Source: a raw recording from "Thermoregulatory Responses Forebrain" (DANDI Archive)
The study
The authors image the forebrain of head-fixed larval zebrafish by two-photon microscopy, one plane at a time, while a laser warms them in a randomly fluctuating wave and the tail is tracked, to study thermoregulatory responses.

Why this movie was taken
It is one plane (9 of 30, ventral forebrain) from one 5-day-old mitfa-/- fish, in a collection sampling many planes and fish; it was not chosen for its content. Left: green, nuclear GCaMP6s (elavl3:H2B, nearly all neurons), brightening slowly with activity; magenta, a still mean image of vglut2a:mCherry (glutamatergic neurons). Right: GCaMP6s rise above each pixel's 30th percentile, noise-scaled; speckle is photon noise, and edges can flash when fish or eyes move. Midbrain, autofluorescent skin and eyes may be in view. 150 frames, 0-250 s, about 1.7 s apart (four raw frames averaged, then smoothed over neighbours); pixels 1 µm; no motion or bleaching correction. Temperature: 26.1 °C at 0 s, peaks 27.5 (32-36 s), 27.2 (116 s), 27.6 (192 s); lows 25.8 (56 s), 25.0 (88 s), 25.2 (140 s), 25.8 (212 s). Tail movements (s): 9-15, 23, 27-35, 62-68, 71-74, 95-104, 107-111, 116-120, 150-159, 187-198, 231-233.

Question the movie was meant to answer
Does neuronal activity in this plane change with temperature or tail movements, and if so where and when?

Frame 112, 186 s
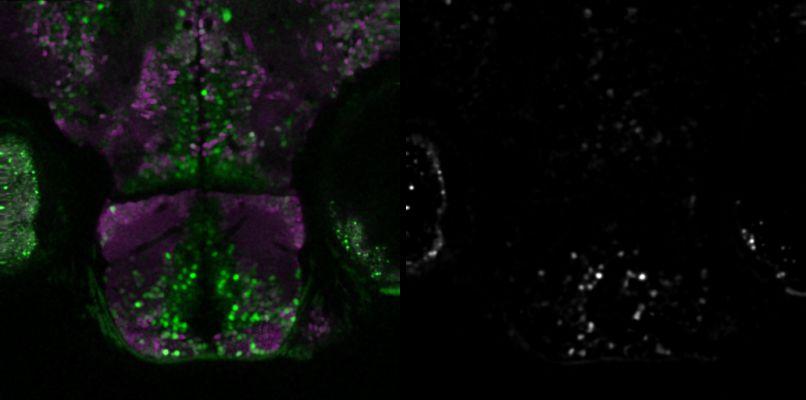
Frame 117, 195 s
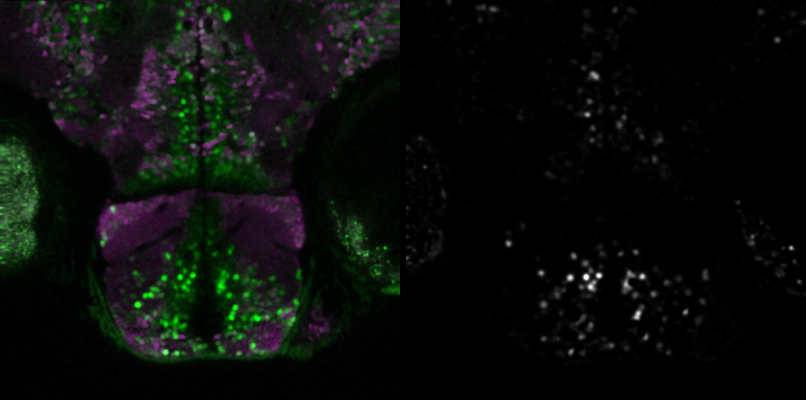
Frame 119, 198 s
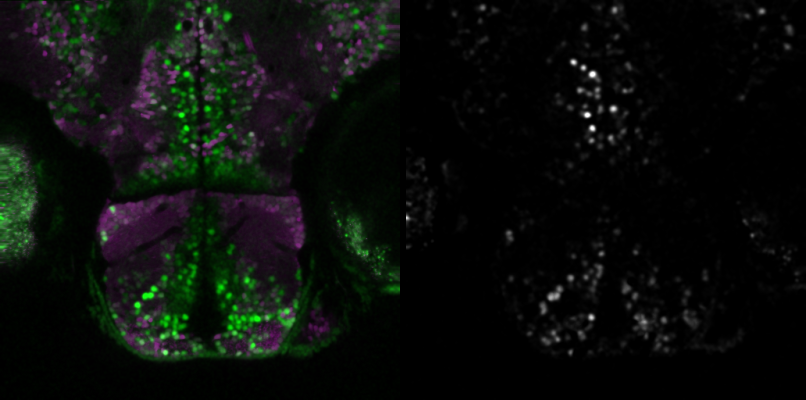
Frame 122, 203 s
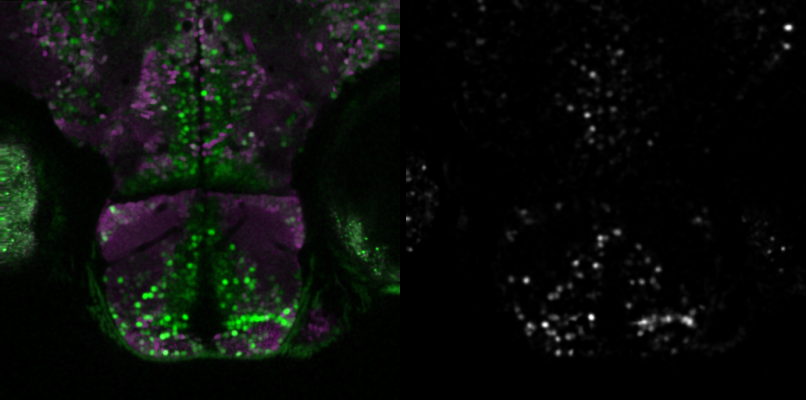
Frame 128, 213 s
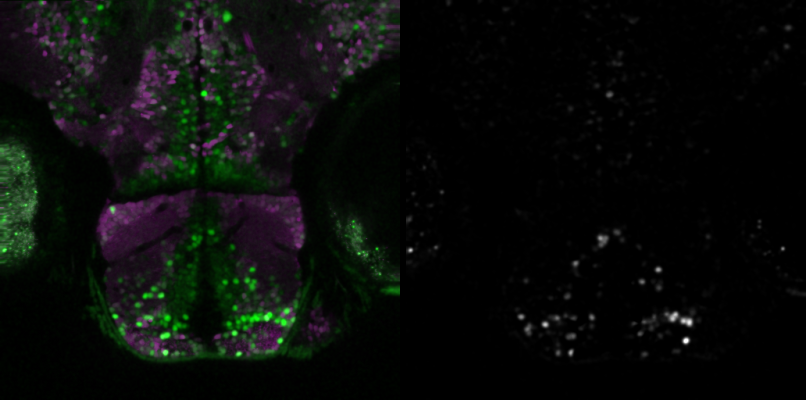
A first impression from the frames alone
A single swim-off neuron is silenced during sustained swimming and recovers within seconds. The frames show this neuron falling from 188 s to under a third of its level by 193 s, staying low to 198 s and returning by 203 s. It also dims in the other longer bouts (9-15, 27-35, 62-68, 95-104, 150-159 s) and dips by only about a quarter in the 2 s bout at 231-233 s. The 188-193 s fall precedes the visible tissue shift, while nearby paramedian neurons brighten, so inhibition is likelier than displacement. A tonically active cell gated off by locomotion could hold a rest state, set arousal or carry a motor efference signal; that role is inference. Caveat: it also dims partly at 57-60 and 81-88 s without recorded swimming.

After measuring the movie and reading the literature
One always-on brain cell goes quiet during swimming
In one young zebrafish, one very bright nerve cell beside the brain's midline, active at rest, dimmed in all eight recorded tail-movement episodes of two seconds or more that began while it was bright; it also dimmed three times with no recorded movement, and why it dims is untested.

The evidence is one cell in one fish. Three dips occurred without recorded movement, no other movie shows an equivalent, and the decisive control, mCherry recorded over time, is not in the files.

Within those limits the observation holds. A very bright nucleus beside the diencephalic midline dims and recovers in 8 of 8 bouts of at least 2 s that begin while it is bright. Two further bouts began with it low, and a brief movement at 23 s changed it by only 13%. In the cited event it falls from 0.64 at 186 s to 0.17-0.18 by 193-198 s and returns by 203 s. Clipping makes the falls minimum estimates.

It is an outlier: the lowest swim correlation of 445 nuclei (-0.86; next -0.67), beyond the shift null. Among 161 diencephalic nuclei it alone is below -0.5, whereas 57 exceed +0.3. Temperature does not explain it: its resting level is equal at 25.6 and 26.8 °C.

Tissue movement is the main technical rival. At the bout minima, 81 nuclei within 60 µm-scale pixels keep a median of 0.98-1.30 of their pre-bout level, and no more than 6 fall below 0.6; a distant bright nucleus and an mCherry neighbour are also steady. Averaging and smoothing blur timing but cannot make one nucleus lose most of its signal.

Three results count against strict swim-locking. At 79-88 and 244-250 s the cell dims as image correlation drops and the distant nucleus fades, but local nuclei are on average little changed, so displacement is likely rather than proven. At 57-60 s it dims about 25% with no such sign. It also stays low between bouts at 104-107 s. An episode-level or arousal state therefore remains possible. A clean off-bout test gave 0 dips in 24 windows, but its margins leave out most of those times.

What is seen is a bout-locked fall in nuclear calcium signal. The speed is compatible with firing stopping. Inhibition, loss of excitation, reafference, cell identity and function are untested. Deeper dips in longer bouts are expected from indicator decay and add little.

Five other fish gave no convincing match, but they moved rarely and briefly, and this cell itself passes only 2 of 3 movements of 4 s or less: weak evidence of absence.

The source paper, as far as read, maps pooled behaviour neurons without describing such a cell. The nearest opened result is a walk-inhibited serotonergic component in flies; in larval zebrafish, cerebellar cells silenced by visual motion. New here is a single tonic paramedian diencephalic example, which the full unclipped dataset could test.

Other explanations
1. Displacement or focus shift during bouts: about 5%. Local nuclei, an mCherry neighbour and a distant bright nucleus hold steady. A cell-sized local shift cannot be excluded without time-varying mCherry.
2. Temperature (cold-active cell): about 3%. r with temperature -0.24; non-swim r +0.14; deep dips at 26.2 and 27.6 °C.
3. Lost tonic excitation or tail reafference instead of motor-command inhibition: about 50%; not separable at 1.7 s sampling.
4. A slower arousal or bout-cluster state: about 35%. For: low at 104-107 s and the 57-60 s dip before the 62 s bout. Against: prompt recovery after most bouts.
5. Chance choice among many cells: under 1% (shift null).
The percentages for 3 and 4 are about mechanism and overlap with the best explanation.

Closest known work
Nearest opened: PMC10168698 (matched passages): in flies most components rise during walking but a serotonergic AVLP component is inhibited. Same kind of minority movement-off signal; differs in species, region and resolution. Left as new: one tonic paramedian diencephalic cell in larval zebrafish.
PMC10310322 (opened in part): same dataset; behaviour neurons counted and mapped, this cell type not described in the passages read.
PMC6134141 (opened, matched passages): larval zebrafish cerebellar cells, possibly constitutively active, shut off by a moving visual stimulus that also evokes swimming; stimulus-locked and cerebellar.
PMC4841782 (opened, matched passages): contralateral ARTR activity falls after turns; hindbrain, direction-specific.
PMC12393609 (opened; search terms gave no match).
PMC6947483 (abstract only): motor behaviour inhibits lateral line hair cells.
PMC5444900 (abstract only): Purkinje activity during fictive swimming.

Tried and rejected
Could processing have made it? The movie averages four raw frames, smooths 1-2-1 in time and clips the peak. This blurs onset by about 2-3 s and understates depth, but cannot produce falls to 0.2 lasting several frames in one nucleus alone. The left panel was measured, so baseline scaling of the right panel plays no part. A 250 s excerpt chosen from a longer recording could flatter the consistency; the remaining raw frames are not available.
Dismissing 79-88 and 244-250 s as displacement: only partly justified. Image correlation drops, the distant nucleus falls from 0.60 to 0.30-0.35 and 0.33, and 11 of 81 local nuclei lose over 40% at 81-87 s; but the local median is 1.05 at 81-87 s and 0.89 at 247-250 s, so a real dip of this cell is not excluded.
57-60 s: local median 0.95, cell 0.78; unexplained.
Duration scaling as evidence of graded control: rejected, expected from indicator decay.
Decay fit on an unsaturated annulus: too noisy.
Other negative cells as swim-off: 20 of the next 24 are telencephalic and 18 of 24 are at least as tied to temperature.
Strict test on only the three movements of 4 s or less: the cell passes 2 of 3, so it has little power for brief movements, which weakens the negative result in other fish.
15976488 at (224,54) and (216,69): dip in 3 of 3 bouts but vary as much elsewhere.

